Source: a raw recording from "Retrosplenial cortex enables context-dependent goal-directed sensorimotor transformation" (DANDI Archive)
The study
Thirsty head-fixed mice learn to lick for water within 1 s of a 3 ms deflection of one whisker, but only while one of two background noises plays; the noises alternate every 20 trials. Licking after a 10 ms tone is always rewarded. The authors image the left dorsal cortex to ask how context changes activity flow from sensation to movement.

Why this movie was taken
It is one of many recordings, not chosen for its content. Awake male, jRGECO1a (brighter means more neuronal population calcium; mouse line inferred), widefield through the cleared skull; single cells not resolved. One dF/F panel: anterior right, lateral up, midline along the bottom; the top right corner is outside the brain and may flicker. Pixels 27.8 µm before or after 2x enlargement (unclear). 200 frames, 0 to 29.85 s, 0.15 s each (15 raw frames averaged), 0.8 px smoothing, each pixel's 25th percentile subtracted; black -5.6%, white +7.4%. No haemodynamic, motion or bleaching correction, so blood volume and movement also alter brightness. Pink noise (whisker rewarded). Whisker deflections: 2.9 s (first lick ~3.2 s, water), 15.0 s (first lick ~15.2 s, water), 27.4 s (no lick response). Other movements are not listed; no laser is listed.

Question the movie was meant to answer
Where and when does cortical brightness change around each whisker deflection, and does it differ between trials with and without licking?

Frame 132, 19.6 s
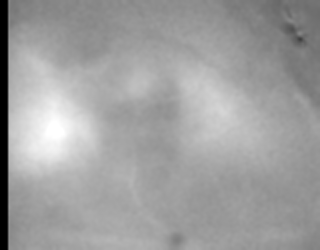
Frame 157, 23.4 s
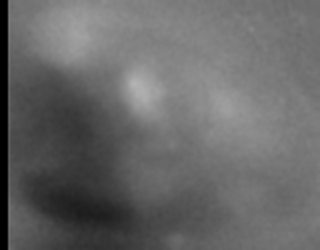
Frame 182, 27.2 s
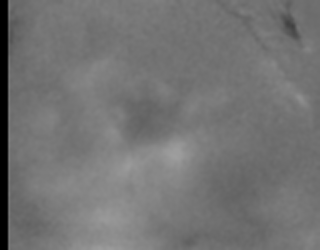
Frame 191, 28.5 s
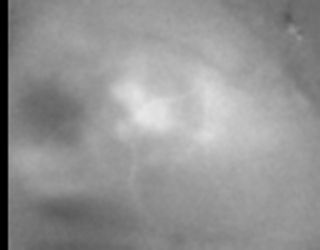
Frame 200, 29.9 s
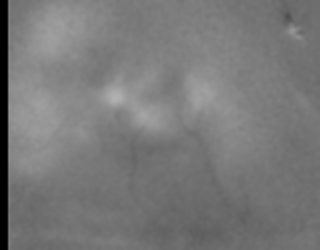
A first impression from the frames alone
Visual cortex refills from a posterior core behind a crescent-shaped trough, and the crescent's territory then becomes the bright arc. Seen: at 23.4 s posterior cortex is broadly dim. At 23.85 s a bright core has reappeared at the posterior edge, bordered in front by a narrow, sharply curved dim band. By 24.6 s a bright arc lies at about that band's position, reaching the rear of whisker cortex. Inference: activity may have re-entered visual cortex as an outward, anterior-going wave, with the crescent as the last silent rim; a retinotopic wave or surround suppression would also fit. Established: travelling waves and retinotopic maps exist in mouse visual cortex. The notes mention the focus but not the crescent or the succession. It is one event, and the 0.15 s averaging may join separate local recoveries.

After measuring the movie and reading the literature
Visual cortex brightens core first, rim last
After a brief quiet spell in one awake mouse, the presumed centre of visual cortex brightened about 0.2-0.3 s before a curved strip along its front edge; dark strips there were seen 34 times in five recordings, but this core-then-strip sequence passed our test only twice, so it is one ordering among many and not shown to be a wave.

The tests that would settle whether this is a wave (raw 100 Hz latency maps, retinotopy, eye video, haemodynamic correction) could not be run, and the tests of repetition mostly went against a rule. The fully ordered sequence was found in 1 of 9 dark-strip runs in this movie and 1 of 25 in four other calcium movies, the latter not inspected by eye.

What is seen is one event. About three and a half seconds before the last whisker deflection, posterior cortex went quiet and came back unevenly. At 23.7-24.0 s a patch where primary visual cortex is expected brightens while a curved strip along its anterior edge, towards whisker cortex, stays dark. At 23.85 s the core is at +1.6% and the strip at -1.5%, against 0.12% noise; by 24.6 s the core is at 1.4% and the strip at 3.0%. Half-rise is 23.83 s in the core and 24.05 s in the strip. The quiet skull edge and ordinary edge energy argue against movement.

Two corrections apply. The trough barely moves and closes from both sides: cortex in front crosses zero at about 23.65 s, the core at 23.70 s, the strip at 24.05 s. The later bright ridge lies about 0.4-0.5 mm in front of the trough, overlapping but not coinciding.

I favour two territories with separate time courses (about 55%) over a travelling wave (about 30%). Peak times step from 24.25-24.34 to 24.57-24.69 s, and the strip was lowest before the core rose. Against me, the leading edge is graded at about 4 mm/s, SVD could not separate simulated alternatives, 0.15 s averaging could turn a wave into steps, and looser event matching in this movie has the strip later 8 times and earlier twice. Stricter matching over five calcium movies gives 18 later and 21 earlier of 56.

A dark strip at this border appeared in 34 runs in five calcium movies, laser and join frames excluded, and in none in the single tdTomato movie. The per-pixel baseline can influence such level counts, not the lag or the reversal. One control leaves a small artefact probability. Area names, firing and cause are inferred.

The source passages I read treat stimulus-aligned activity and pre-stimulus correlations, not this event. The nearest paper I opened, PMC10015011, already reports local sources, sinks and standing waves in awake mouse cortex; PMC5550430 analysed standing versus travelling activity in V1 and higher areas in epilepsy. What remains new is only this single shape and sequence: a new case of a known kind.

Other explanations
Anterior-going travelling wave, about 30%. For: graded leading edge at about 4 mm/s, later anterior peaks; looser matching in the main movie gives the strip later in 8 and earlier in 2 of 16 upward crossings, some reusing a strip crossing; dark-then-bright order 6 times, reverse 3. Against: cortex in front recovered before the core, the trough does not advance, no intermediate peak times (0.15 s bins and parabolic interpolation weaken this); mutual-nearest matching gives 18 strip-later and 21 strip-earlier of 56 upward crossings in five calcium movies (main movie 5 and 2).
Surround suppression or retinotopic response to gaze or visual input, about 10%. For: strip low while core turns on. Against: strip was lowest beforehand. No eye video.
Blood volume, motion or light, about 5%. For: no correction. Against: rapid reversal, no vessel form, quiet skull edge and edge energy, 0 runs in one tdTomato control even with a threshold scaled to its core sd. One control mouse with smooth gradients cannot exclude it.

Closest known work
Nearest opened: PMC10015011 (passages), voltage imaging with local sources, sinks, saddles, plane and standing waves in awake mouse cortex. Same: local expanding or contracting patterns. Differs: voltage and statistical; no crescent at this border in the passages read. Left as new: only this one described shape and sequence.
PMC5550430 (passages opened): interictal V1 events are standing waves including higher areas; seizures then propagate. Same: standing-versus-travelling question. Differs: epileptic; no surround decrease seen.
PMC9376099 (abstract opening only): evoked feedforward waves from V1 going rostrally; differs in being evoked and 30-50 Hz.
PMC12436497, PMC13537763 (openings only): RL and parietal maps, relevant to strip identity only.

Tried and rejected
Core-strip cross-correlation peaks at zero lag in every movie, roughly symmetric in the calcium movies: no preferred direction. Event lags depend on matching: mutual-nearest shows no pooled direction, looser matching in the main movie leans to strip-later, 8 to 2, and recovers this event at +0.29 s. Template correlation with f160 was too permissive. Equal-area overlap of crescent and arc, 46% at f165 against 24% chance, was contaminated by a medial dark patch. SVD did not separate simulated wave from patches. Phase-correlation shifts failed and were replaced by edge-energy and skull-corner measures. Earlier counts in rec_16214100 included laser and join frames; a check excludes them.
Processing: averaging 15 raw frames could join separate recoveries or blur a wave into steps; subtracting each pixel's 25th percentile could shift static strip contrast, but cannot make the strip change from below to above the core or alter the half-rise lag; excerpting 30 s limits the counts.

